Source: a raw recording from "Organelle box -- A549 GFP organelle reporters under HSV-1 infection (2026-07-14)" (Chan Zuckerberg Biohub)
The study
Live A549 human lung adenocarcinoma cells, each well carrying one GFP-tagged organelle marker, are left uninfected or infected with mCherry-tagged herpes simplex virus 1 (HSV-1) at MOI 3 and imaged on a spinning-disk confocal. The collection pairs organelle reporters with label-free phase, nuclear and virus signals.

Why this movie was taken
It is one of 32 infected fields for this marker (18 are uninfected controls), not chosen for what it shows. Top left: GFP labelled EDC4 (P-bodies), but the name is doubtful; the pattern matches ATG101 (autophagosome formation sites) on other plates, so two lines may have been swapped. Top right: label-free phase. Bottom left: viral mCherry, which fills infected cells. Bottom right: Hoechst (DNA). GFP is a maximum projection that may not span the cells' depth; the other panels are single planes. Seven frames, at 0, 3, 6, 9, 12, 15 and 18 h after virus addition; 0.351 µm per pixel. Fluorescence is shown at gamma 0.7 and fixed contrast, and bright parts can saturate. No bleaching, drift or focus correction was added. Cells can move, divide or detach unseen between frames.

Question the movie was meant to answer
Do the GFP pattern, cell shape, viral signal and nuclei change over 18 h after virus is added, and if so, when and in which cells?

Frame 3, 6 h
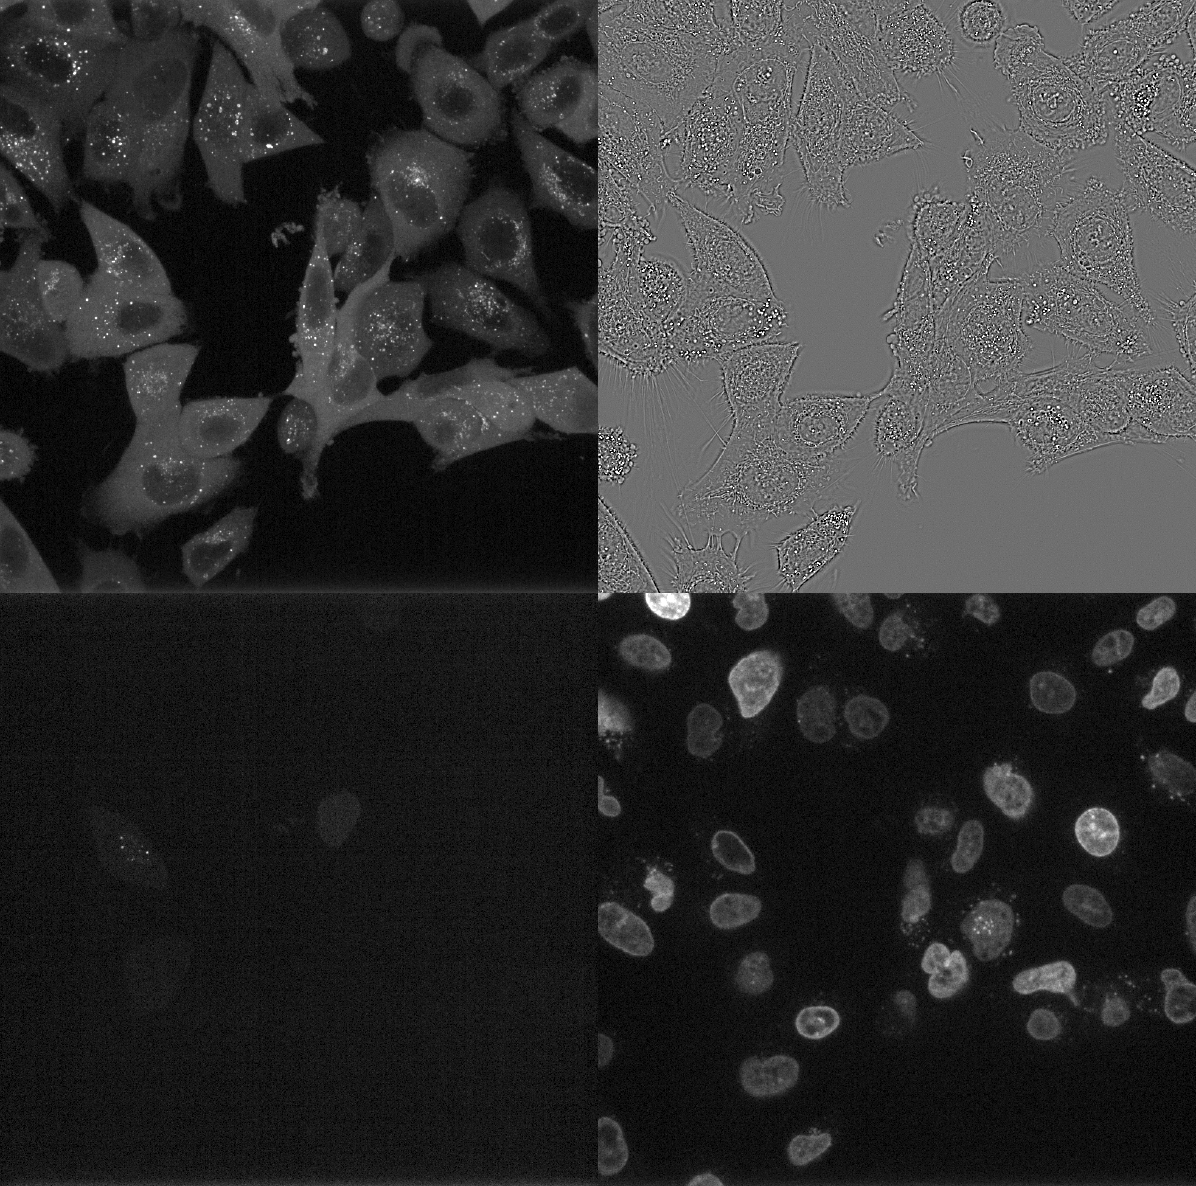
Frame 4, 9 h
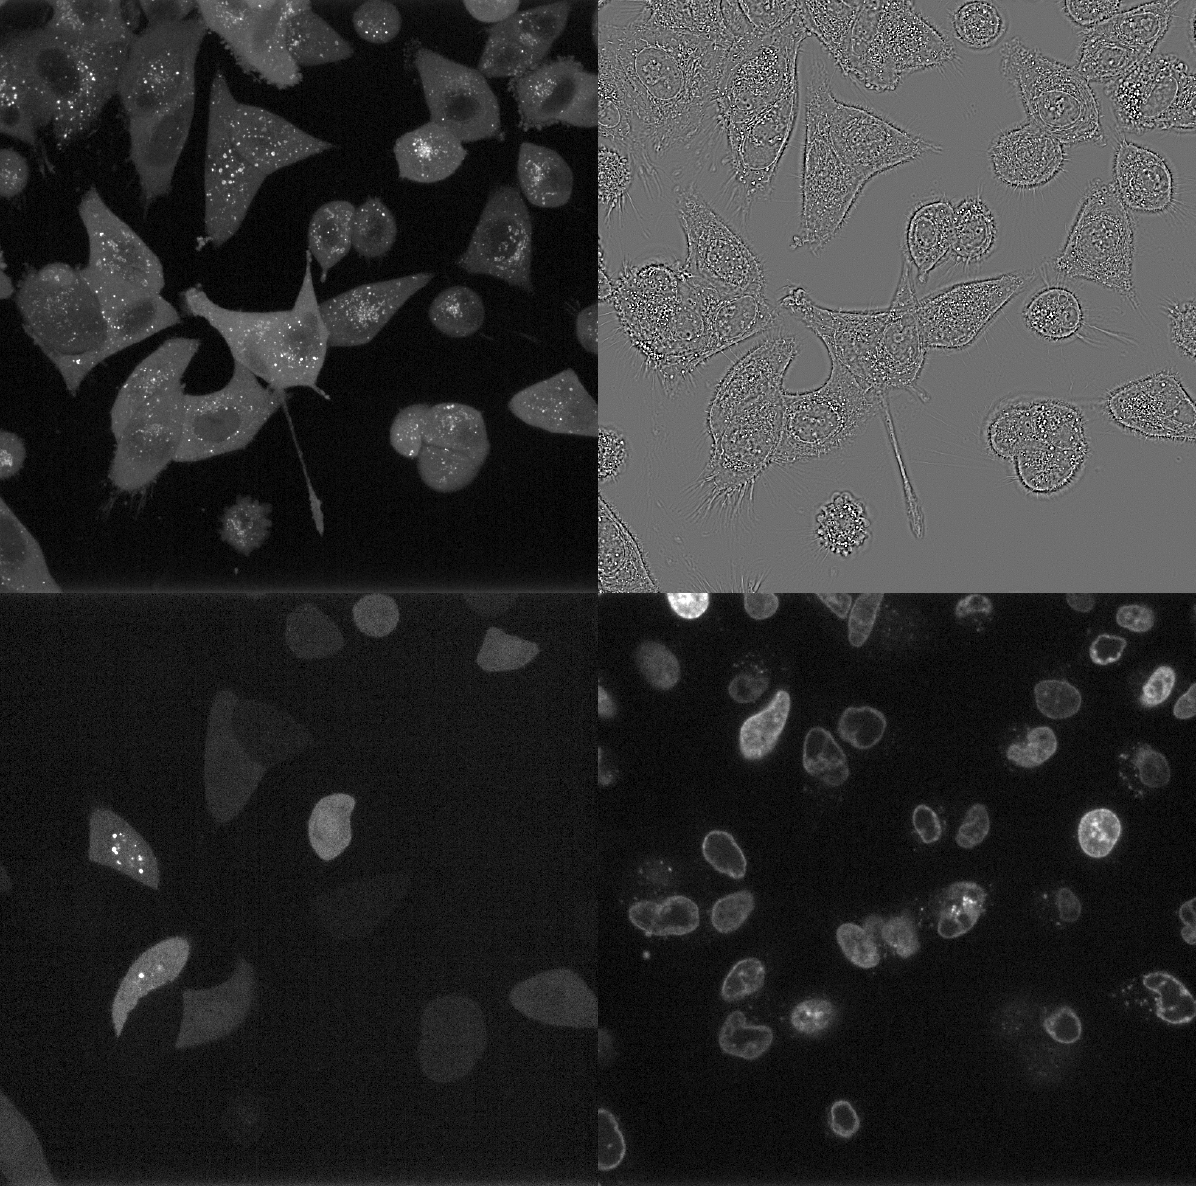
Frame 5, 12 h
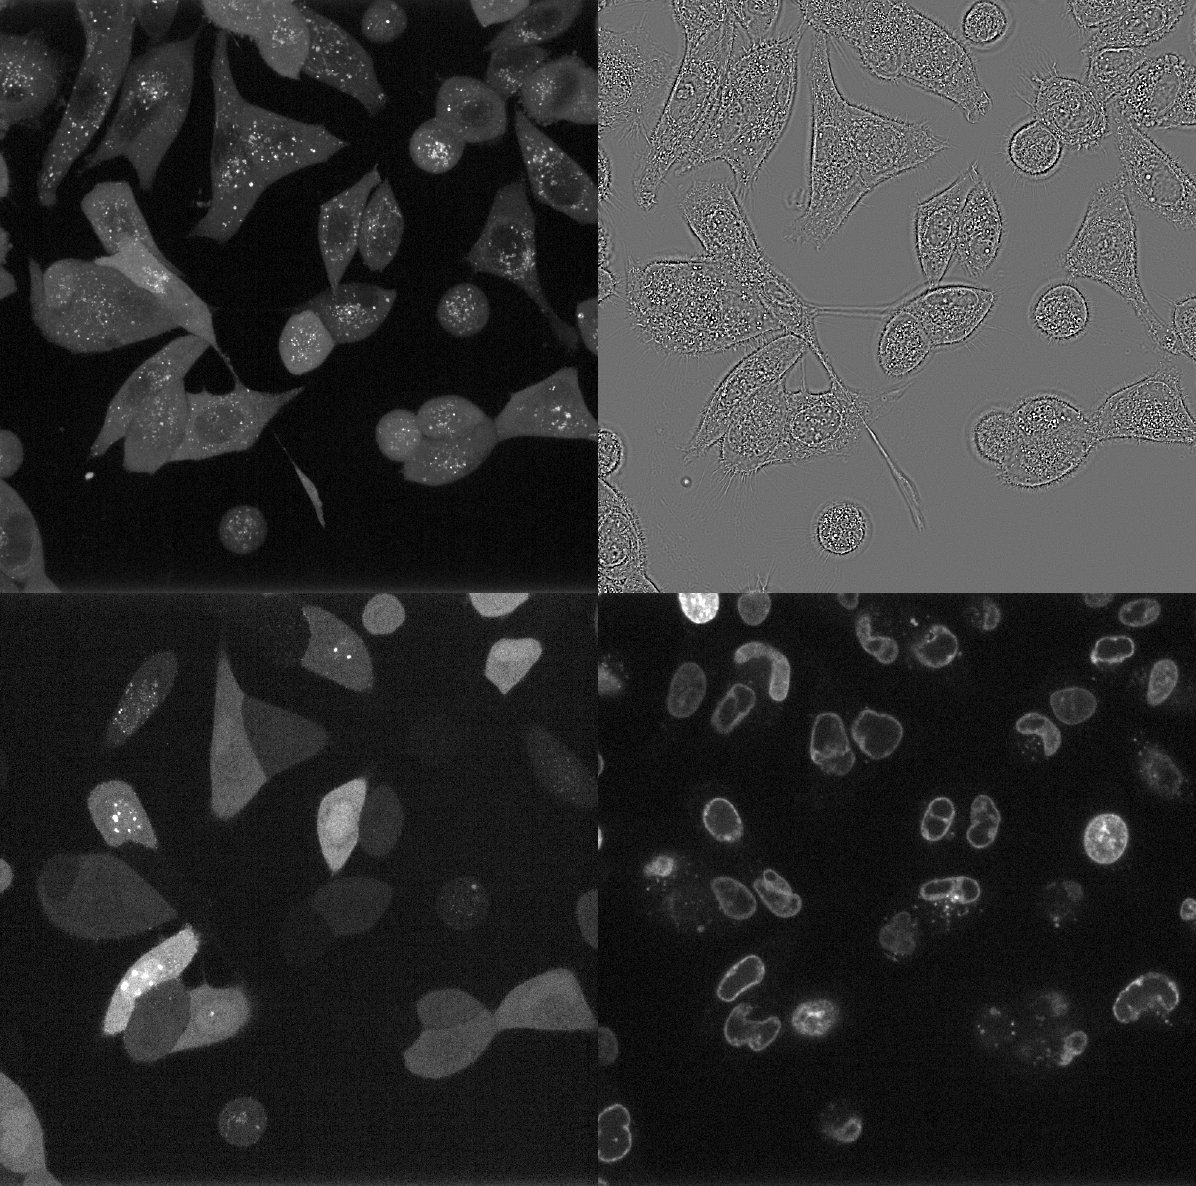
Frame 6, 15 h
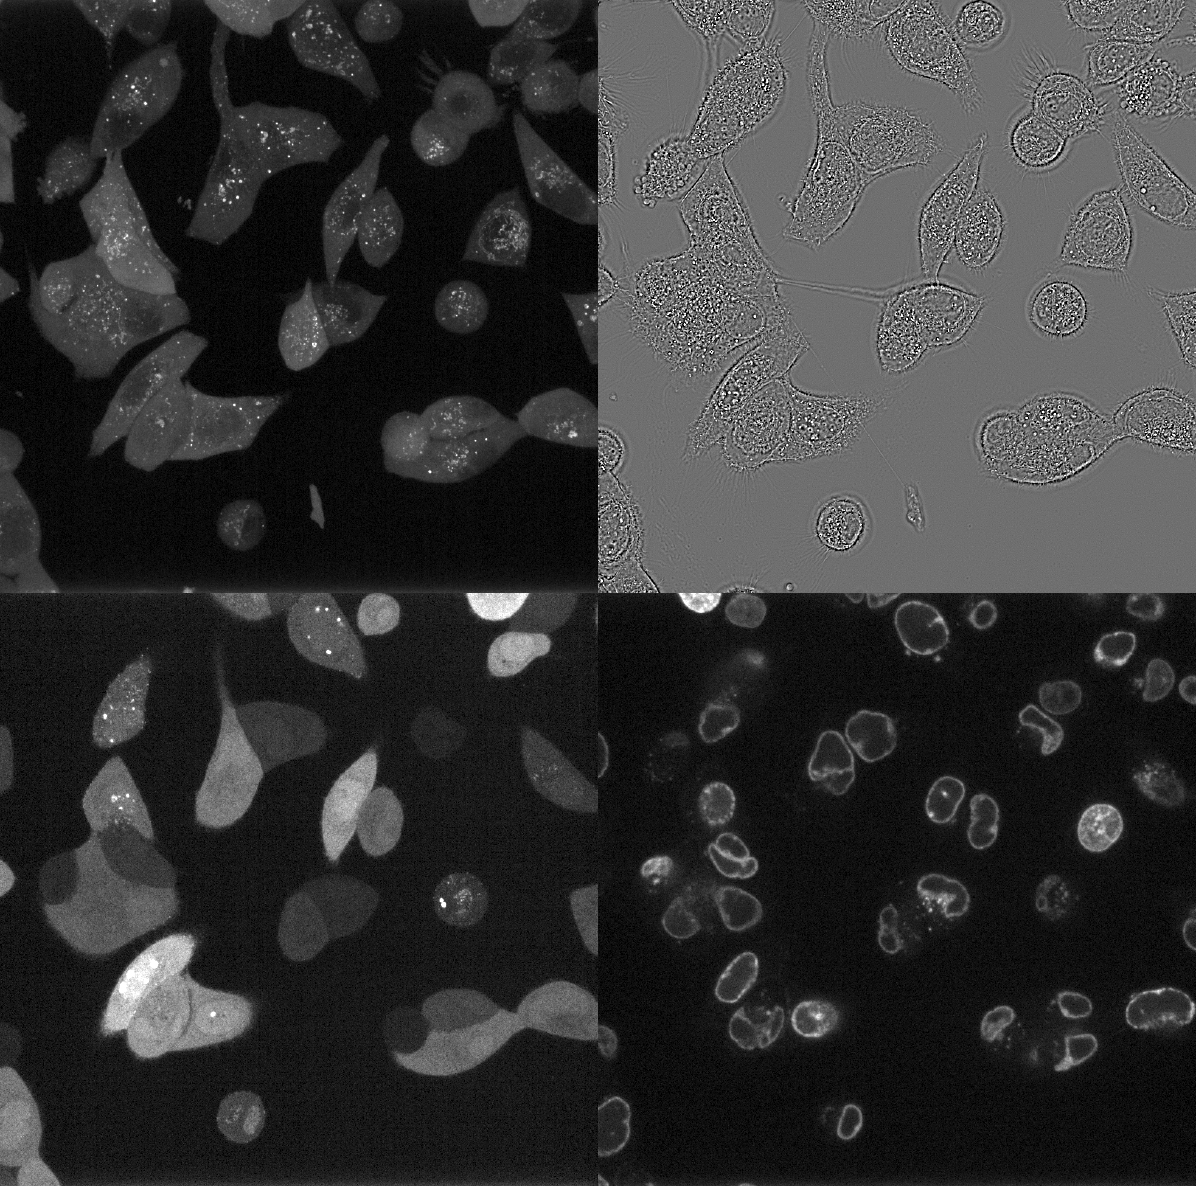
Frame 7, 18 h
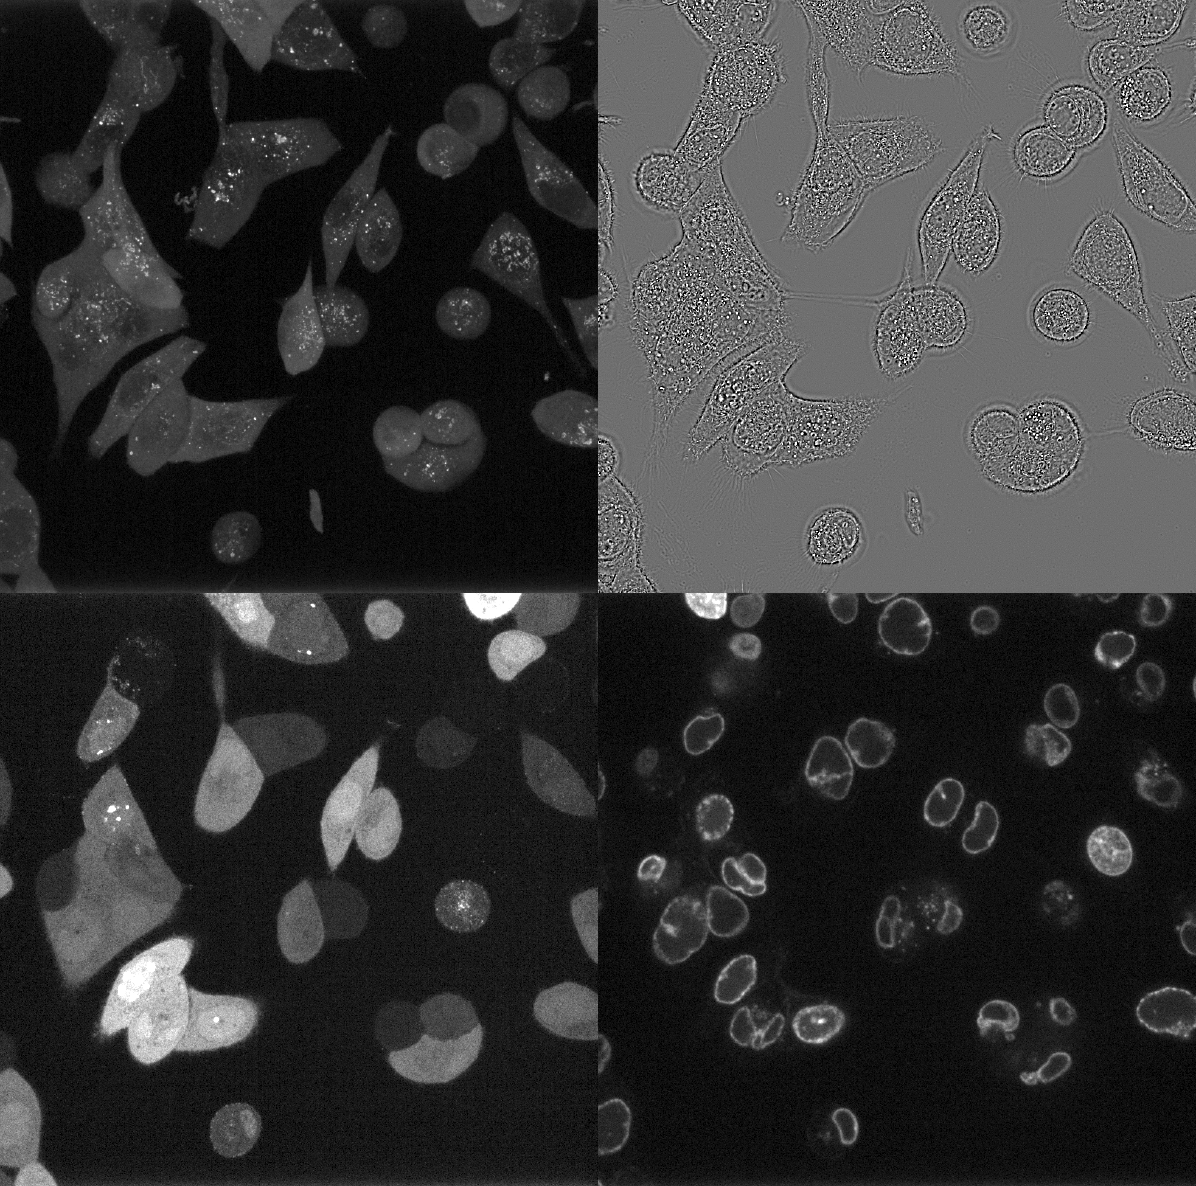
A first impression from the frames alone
Infected cells fall into two mCherry patterns, dotted or diffuse, that do not follow brightness. Frames: the pointed cell shows bright nuclear-area mCherry dots at 6 h, when its diffuse signal is barely above background, and keeps them to 18 h. The left triangular cell and left spindle cell become as bright or brighter yet stay diffuse, with no comparable discrete dots. Background: the reporter is described as filling infected cells, so discrete bodies in only some cells are unexplained. Inference: cells may differ in replication-compartment architecture, in reporter partitioning or aggregation, or in the viral genomes they carry. A single mCherry plane could miss dots, but would have to do so repeatedly in the same cells.

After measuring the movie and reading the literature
Viral red forms nuclear dots in some cells
In four filmed fields of cells infected with a red-tagged cold-sore virus, about a third of the nucleus sightings from the fourth frame on held bright red dots while some equally bright neighbours stayed evenly red; what the dots are was not tested, and clumping of a viral red protein is the likeliest guess.

The tests that would name these dots, the identity of the mCherry construct, z-stacks and staining for VP5, ICP8, PML and Hsc70, cannot be run on this movie. The cause is therefore untested. 'Does not follow brightness' also came out only in part.

What is seen: in 4 of 4 infected fields opened, of 32, dotted and diffuse cells coexist; 69 of 210 infected nucleus-frames from frame 4 onward are dotted, against 0 of 429 in two uninfected fields. The pointed cell shows dots inside its Hoechst outline at 6 h, at ten times its diffuse nuclear signal, and keeps them to 18 h. The left triangular and left spindle cells reach equal or higher nuclear brightness with contrast of only 0.03-0.08 against 0.30-0.67. So brightness alone does not set the pattern in these named cells.

Across cells the claim is weaker. Dot contrast correlates positively with brightness (rho 0.33-0.90), partly because noise grows with signal. Dotted nuclei had the higher median in 9 of 13 tested frames, none significant but with small groups. The two patterns are ends of a continuum cut by a threshold I chose. Of 63 steps starting diffuse, 11 became dotted. Of 23 starting dotted, 1 became diffuse, but my rule counts saturated nuclei as dotted; the crescent actually loses discrete dots as its nucleus fills and 13-28% of it saturates. Dotted nuclei are also larger.

Could the imaging have made it? mCherry is a single plane, not a projection or average, so it cannot stack dots from other depths, but it can miss them; rarity of losses argues against this being the whole account without excluding it per cell. Hoechst sharpness is equal in the two groups. Clipping explains part of the crescent. Image reduction may hide small dots: spike-ins of amplitude 0.1 were found in 106 of 141 nuclei, of 0.2 in 136. GFP is a maximum projection, so its chance-level overlap is only approximate evidence against bleed-through.

Inference: a viral mCherry product clumps or collects in nuclear bodies in some cells, beside a soluble pool. The nearest paper I opened, PMC3432071, reports nuclear aggregates of GFP-VP26 in 25% of nuclei at 6 h and 70% at 10 h, dependent on tag and cell type. Newly synthesised protein domains (PMC5051704) are another precedent but occur in nearly all cells. Compartment growth fits the crescent better than the pointed cell. Genome differences are untested.

What remains new is small: same-cell tracking in live A549 with an unnamed reporter. It is mainly a caution against treating mCherry as a uniform fill in these fields.

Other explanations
1. Reporter gathering in replication compartments that later merge (about 0.2). For: crescent goes from dots to a filled nucleus. Against: pointed cell keeps small dots for 12 h; no overall Hoechst exclusion (rank 0.53; per-cell mean 0.56, p 0.07). That test is weak because host DNA is already at the rim, and the filling is partly saturation.
2. Newly synthesised or misfolded protein foci (NPD, VICE) trapping reporter (about 0.1). For: persistent nuclear foci. Against: NPDs reach virtually 100% of Vero cells by 4 h; here 69 of 210 nucleus-frames. Untested by marker.
3. Different viral genomes per cell or a mixed stock (about 0.07). For: neighbouring cells differ. Against: graded distribution, 11 conversions. Untested.
4. Expression level or stage of infection setting dot contrast (about 0.05). For: positive correlation in a check, conversions, larger dotted nuclei. Against: pointed cell dotted at median 0.027 while left spindle is diffuse at 0.26-0.54.
5. Optical: missed planes, focus, bleed-through (about 0.03 as the whole explanation). Against: equal sharpness, few losses, chance GFP overlap. For: one mCherry plane; the spike-in tests detection, not missed planes.

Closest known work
Nearest: PMC3432071 (opened in part), HSV-1 with fluorescent VP26. Same: bright nuclear bodies in a subset of nuclei, fraction rising with time, dependent on tag and cell type, titled as neither replication compartments nor PML bodies. Differs: known capsid fusion, fixed Vero/RPE cells, mRFP-VP26 gave few aggregates. Left as new: only the same-cell 3-hourly tracking in live A549, with an unnamed mCherry construct.
PMC5051704 (opened at matched passages): newly synthesised protein domains. Same: persistent small nuclear foci. Differs: HPG label, virtually all cells positive by 4 h.
PMC5138200 (opened at matched passages): OK11, CMV-driven mCherry with a nuclear localisation tag. Differs: passages read do not report dots.
PMC5019400 (opened at matched passages): viral genomes as compartments or multiple spots. Differs: DNA-FISH, neurons.
PMC12204162 (opened at matched passages): HSC70/VICE puncta. Differs: host marker.
PMC2752995 (abstract only): VICE domains beside replication compartments.
PMC12153267 (abstract only): heterogeneous Venus-Us11 brightness.

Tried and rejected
The first detector counted edges and noise as dots; replaced by an all-direction contrast test (crashed after printing controls; rerun). A fixed 0.05 cut mislabelled bright diffuse nuclei, so contrast/median > 0.25 or saturation > 2% was added after seeing the data; counts depend on that choice, and the ratio cut itself makes bright nuclei harder to call dotted. Not supported: GFP bleed-through, focus, autofluorescence. Not settled: brightness dependence, replication compartments. Not run: construct, z-stacks, markers, the other 28 infected fields. A check was refused, so the last literature query was not run. Nearest-nucleus tracking was not checked by eye for every link.

